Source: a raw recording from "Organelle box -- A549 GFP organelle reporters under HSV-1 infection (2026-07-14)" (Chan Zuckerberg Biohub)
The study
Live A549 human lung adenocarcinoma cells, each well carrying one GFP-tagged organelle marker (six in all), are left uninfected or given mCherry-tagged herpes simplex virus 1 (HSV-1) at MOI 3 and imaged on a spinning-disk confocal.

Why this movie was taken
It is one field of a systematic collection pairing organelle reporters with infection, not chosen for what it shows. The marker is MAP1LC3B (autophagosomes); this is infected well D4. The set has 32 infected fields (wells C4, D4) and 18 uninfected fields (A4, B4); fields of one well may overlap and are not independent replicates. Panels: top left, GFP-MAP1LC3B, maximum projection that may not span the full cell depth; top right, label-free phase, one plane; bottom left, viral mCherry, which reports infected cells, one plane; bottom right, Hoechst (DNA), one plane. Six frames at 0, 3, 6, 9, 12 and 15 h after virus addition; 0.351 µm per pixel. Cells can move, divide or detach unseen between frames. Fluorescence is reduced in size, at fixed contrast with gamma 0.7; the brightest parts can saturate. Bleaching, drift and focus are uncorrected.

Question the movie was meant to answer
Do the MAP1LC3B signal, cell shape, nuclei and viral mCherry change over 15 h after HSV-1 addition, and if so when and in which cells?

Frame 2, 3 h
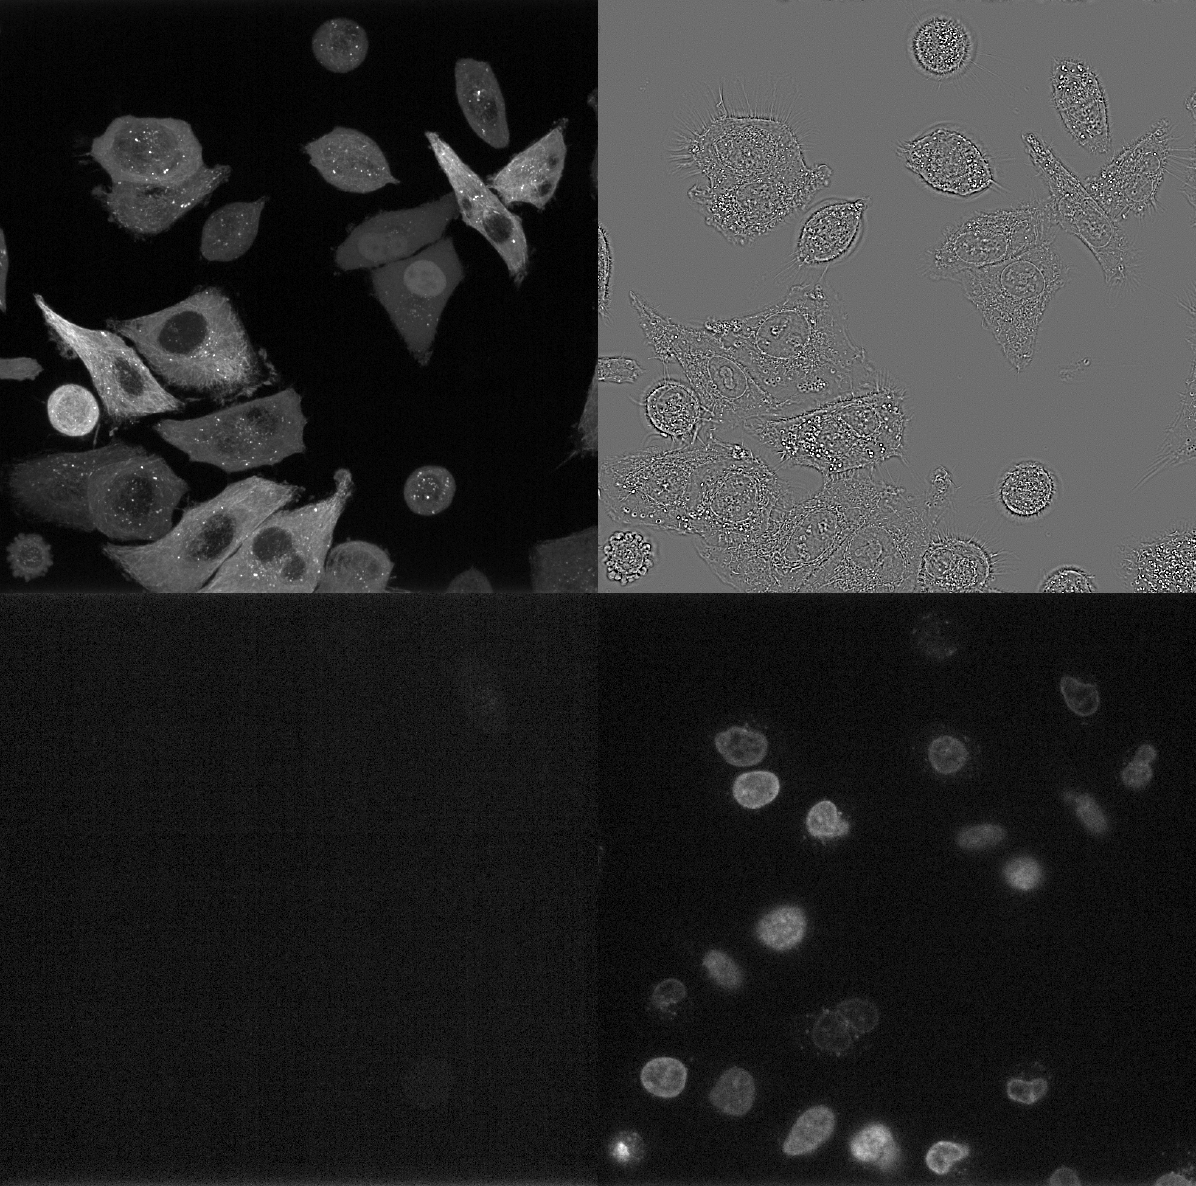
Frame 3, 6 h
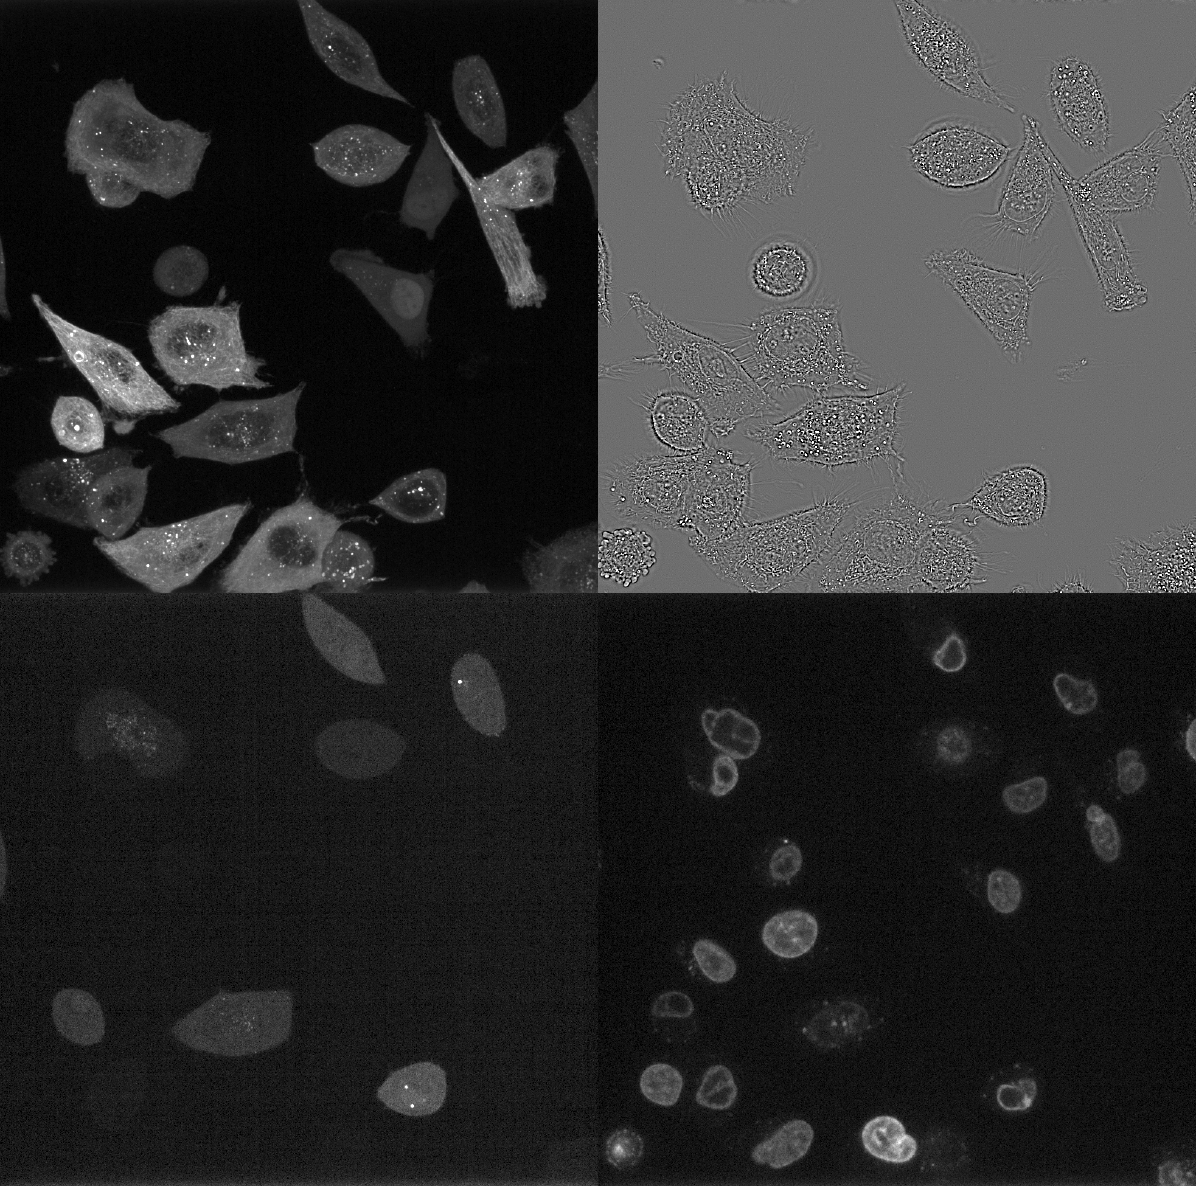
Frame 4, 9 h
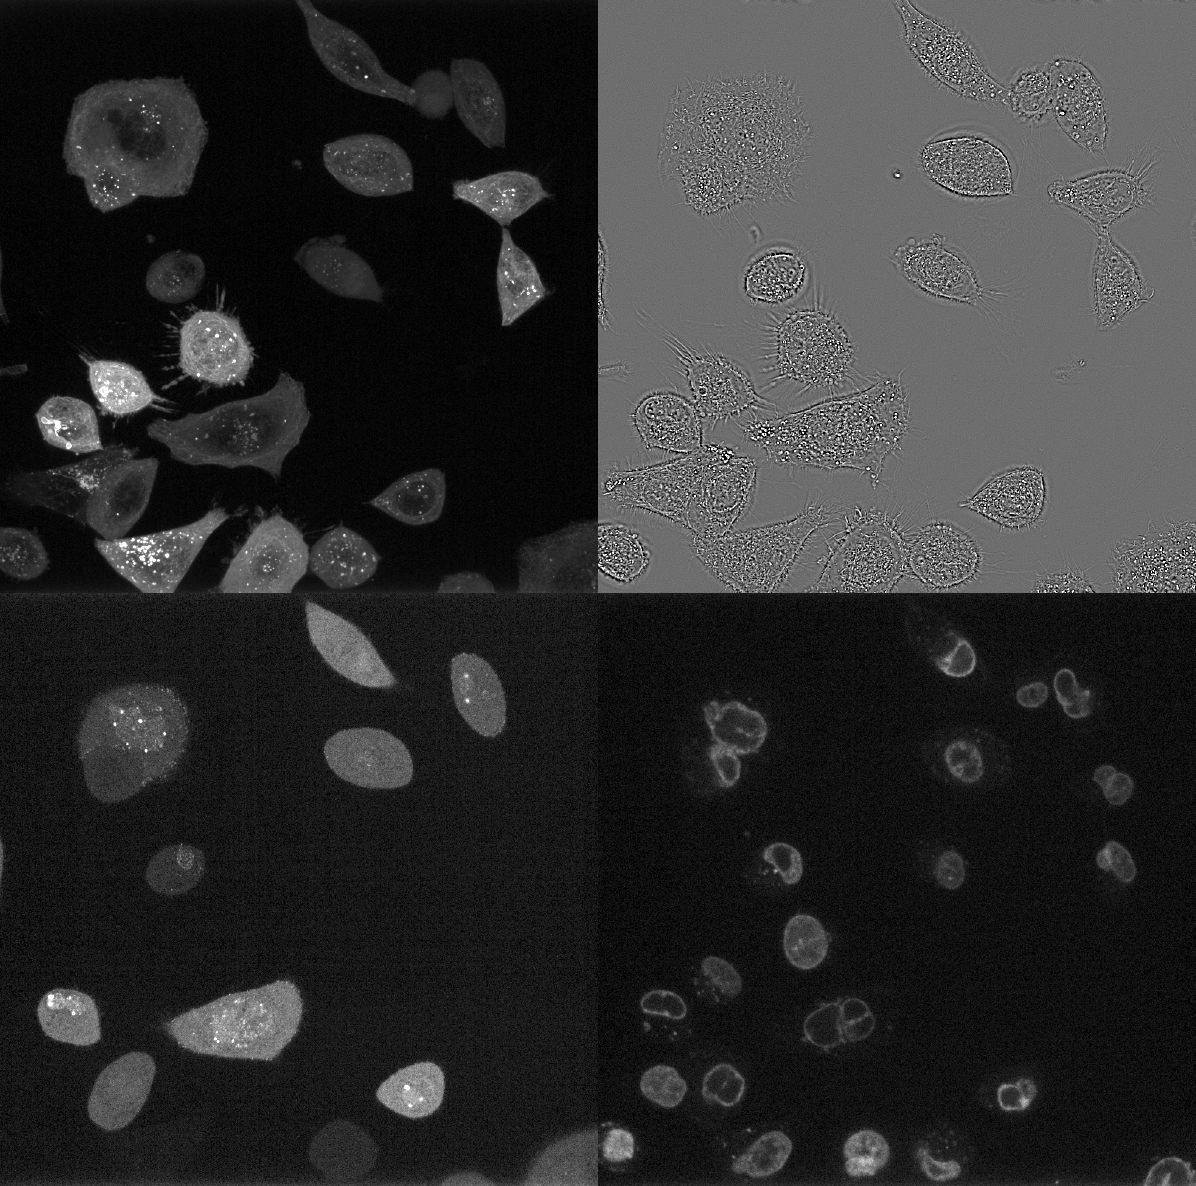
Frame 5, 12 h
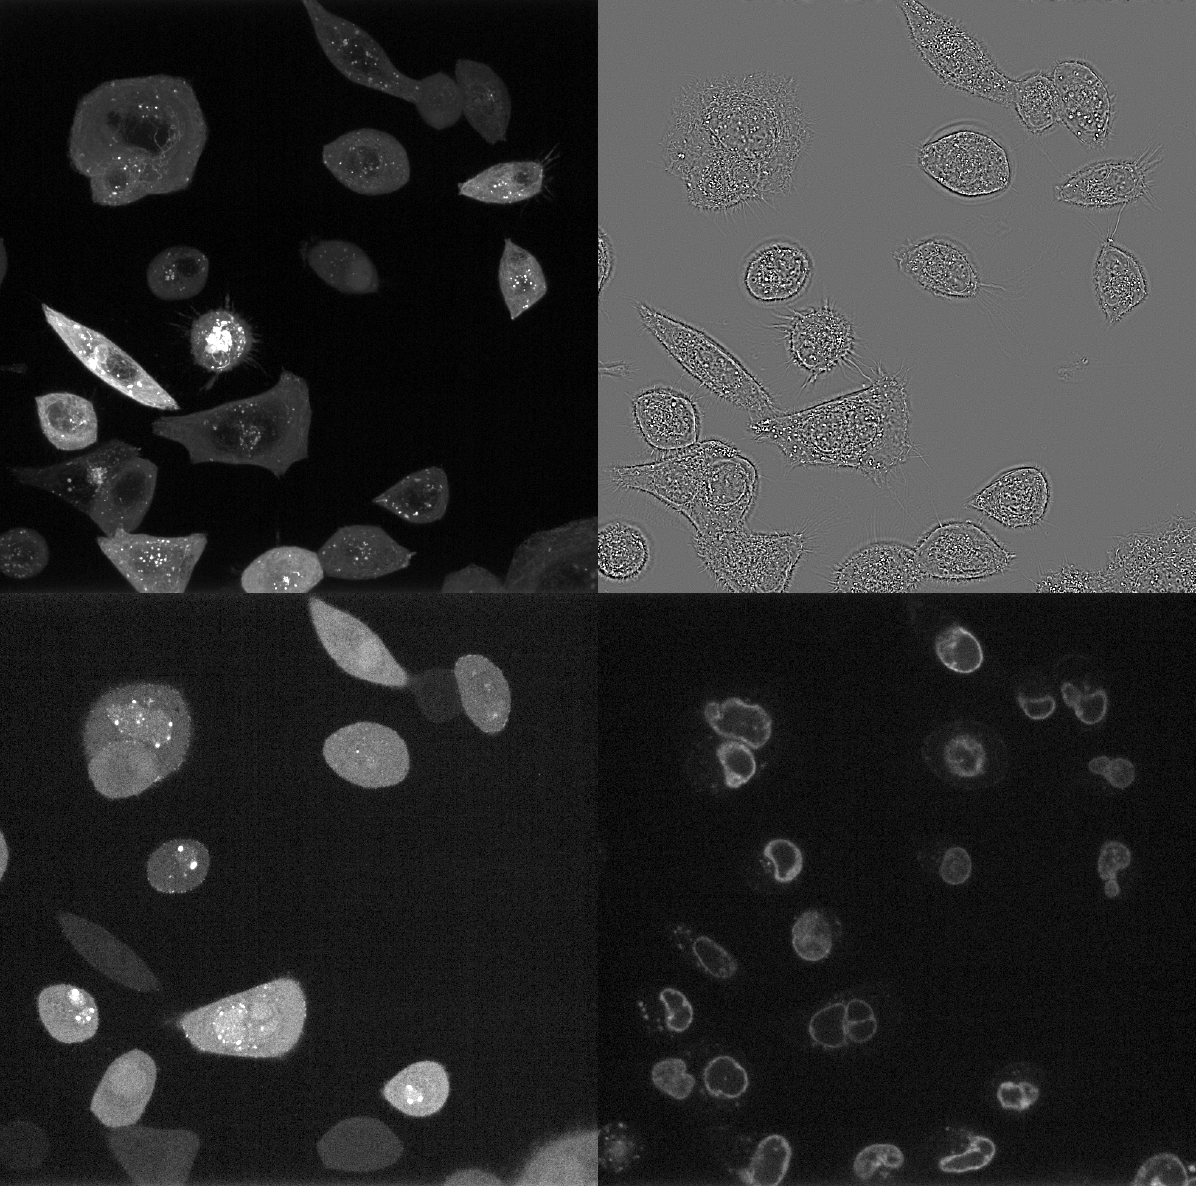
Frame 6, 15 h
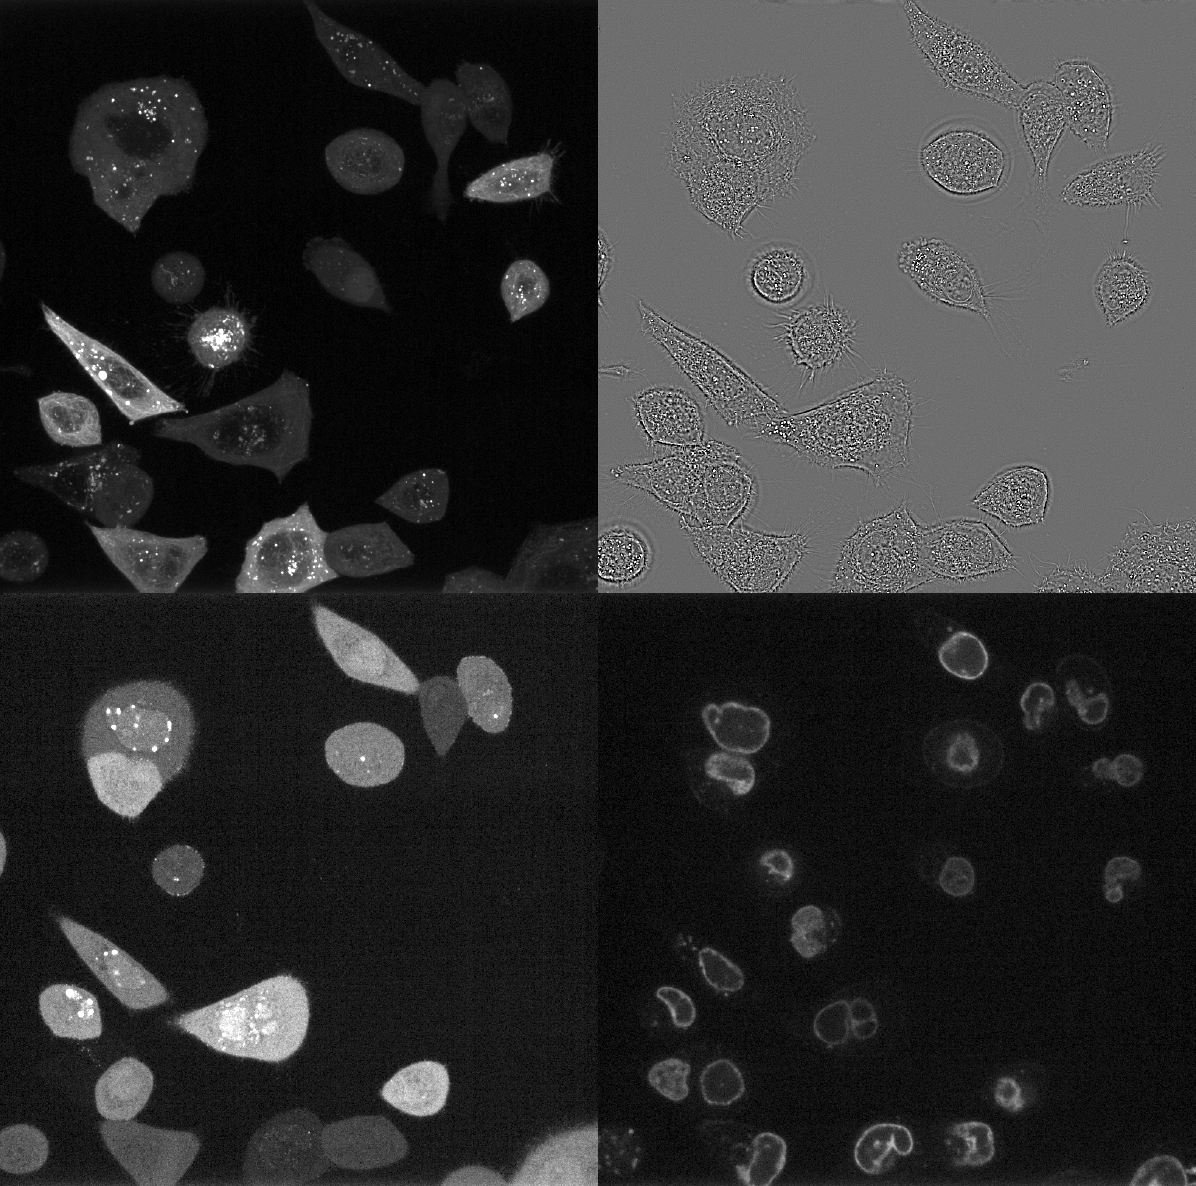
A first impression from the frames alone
LC3B puncta peak around each cell's own mCherry onset, then fade in the one cell followed longest. Seen: three late-starting cells carry conspicuous LC3B puncta in the frame where mCherry first appears, at three different clock times. In the LC3B-rich cell the puncta then fade over 12 and 15 h as mCherry rises. Known: early HSV-1 infection can stimulate autophagy, and viral proteins can later restrain it. Inference: autophagy may follow a short pulse timed to each cell's infection, which averaging over clock time would hide. The spindle cell was also dense with puncta before onset and keeps them at 15 h, and contraction thickens cells, so the pulse is not established.

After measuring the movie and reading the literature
LC3 puncta often crest near viral onset, then dim
In 40 of 53 tracked cells in herpes-infected wells, spots of an autophagy marker were brightest in the frame just before or just as the virus's red protein appeared and they usually dimmed afterwards, but some cells that never turned red brightened, and two also dimmed again, in the same way.

LC3B marks autophagosomes, and bright GFP-LC3B spots can mean more are made or fewer are cleared. The first reader proposed a brief pulse timed to each cell's own infection and said mCherry-negative cells showing the same rise and fall would refute it. Such cells exist: of six tracked cells that never showed mCherry, two rose and fell, and the spiky main-field cell rose as strongly as almost any. The narrower claim below is what survives.

In the main field, the LC3B-rich bottom-edge cell does what was described: its signal triples by 9 h, when mCherry is only just detectable, and falls more than sevenfold by 15 h. The other two do not test a pulse: the spindle cell is LC3-rich from 3 h and its normalised signal is still rising at 15 h; the bright bottom cell turns positive in the last frame.

Across 64 tracked cells in four infected fields, signal peaked in the last negative or first positive frame in 40 of 53 usable cells, against about half when onsets were shuffled within a movie (p=0.0002; strict 38 of 52, p=0.0008). The main field alone gave 7 of 14. Three hours later the signal was lower in 37 of 48 cells and had roughly halved, while total GFP fell by a fifth. Normalised to cell GFP, the fade was smaller and gone by six hours. Unselected segments showed no peak at faint mCherry, and bright and negative cells did not differ in normalised signal. Loss or bleaching of GFP-LC3 may explain much of the fade.

The rise begins early. At time zero infected and uninfected wells match; by 9 h, 50 mCherry-negative cells in infected wells carry about six times the spot signal of 66 control cells, whose signal declined. These cells may be infected below detection, since mCherry is a single plane, or stressed, or responding to neighbours. None of this was tested. There are only two wells per condition.

Processing could contribute: the maximum projection stacks puncta in rounded cells, saturation clips the brightest, and 3 h sampling blurs onset. Contraction alone is unlikely, since area does not predict normalised signal.

The nearest opened paper shows bulk LC3 falling within 4-8 h of infection (PMC11311385); a review describes induction followed by viral restraint (PMC9655901); LC3 clusters occur mainly in antigen-negative neurons (PMC6401484). What is left as new is the descriptive single-cell order in these A549 cells. Deciding tests are bafilomycin, an immediate-early reporter, blinded tracking and ten-minute sampling over all fields.

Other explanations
1. Contraction and projection: rounding concentrates puncta in the maximum projection. For: the never-positive cells that brighten also contract, and cell f fades as it re-spreads by 15 h. Against: area has no effect on Srel (0.02 [-0.26,0.27]); area predicts S positively (1.09), so contraction alone should lower S; area is steady around onset. About 20% as main cause; likely contributes.

2. Loss or bleaching of GFP-LC3 drops puncta below a fixed threshold. For: total GFP falls 0.3 log2 at +3 h and 0.6 at +6 h, controls dim, Srel recovers, bright and negative cells have equal Srel. Against: S falls about three times as much as total GFP at +3 h; clock-adjusted Srel also falls. About 45% as main cause of the fade.

3. Clock time only. For: the rise in negative cells centres on 9 h, and the 9-12 h comparison is null. Against: within-movie onset shuffling. About 10%.

4. Stress or bystander response rather than the cell's own infection. For: mCherry-negative and never-positive cells. Against: nothing decisive; mCherry is one plane, so 'negative' cells may be missed infections. About 40% for the rise.

5. Selection by hand tracking. The unselected segments do not show a faint-mCherry peak, so this is not excluded for the peak at onset.

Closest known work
Nearest opened: PMC11311385 (passages): HSV-1 MOI 10 in H4 neuroglioma cells; bulk blots at 4, 8, 18, 24 h show LC3-II down from 4 h and LC3-I from 8 h, read as early xenophagy with clearance. Same: LC3 falling as infection proceeds. Differs: bulk, endogenous LC3, other cells, no reporter alignment, no puncta rise in the passages read. Left as new: the single-cell ordering in live A549 cells, descriptive only.

PMC9655901 (review, passages): STING/TBK1-linked induction in fibroblasts and myeloid cells, then restraint by ICP34.5, US11 and US3. Same two-phase logic; no onset-aligned traces in the passages read.

PMC6401484 (passages): LC3-GFP mouse ganglia; LC3 clusters mainly in HSV-1 antigen-negative neurons, attributed to interferon. Same: LC3 structures in cells lacking viral signal. Differs: neurons, days, fixed tissue.

PMC12294389 (passages): cytoplasmic GFP-LC3 puncta in infected HOG cells; warns that puncta may be aggregates.

PMC5671993 (abstract opening only): HSV-1 expression onset varies by more than 3 h between cells; no LC3.

PMC6526806 (abstract opening only): TBK1 in HSV-1-induced autophagy.

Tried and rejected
- Number of puncta aligned to onset: small excess at onset, weak fall; the main change is in brightness and size.
- Unselected segments: no significant faint-mCherry peak, so a sharp peak exactly at onset was not accepted.
- GFP bleed into mCherry: rejected in the main field (spiky cell with saturated GFP reads zero mCherry); one LC3-bright cell in C4_15 has dotted mCherry contours, so not excluded there.
- Some masks at contacts and edges are imperfect; main-field masks were computed the same way but not displayed.
- Frame 7 of three movies was not used in tracks. Only 4 of 32 infected fields were available to measure.

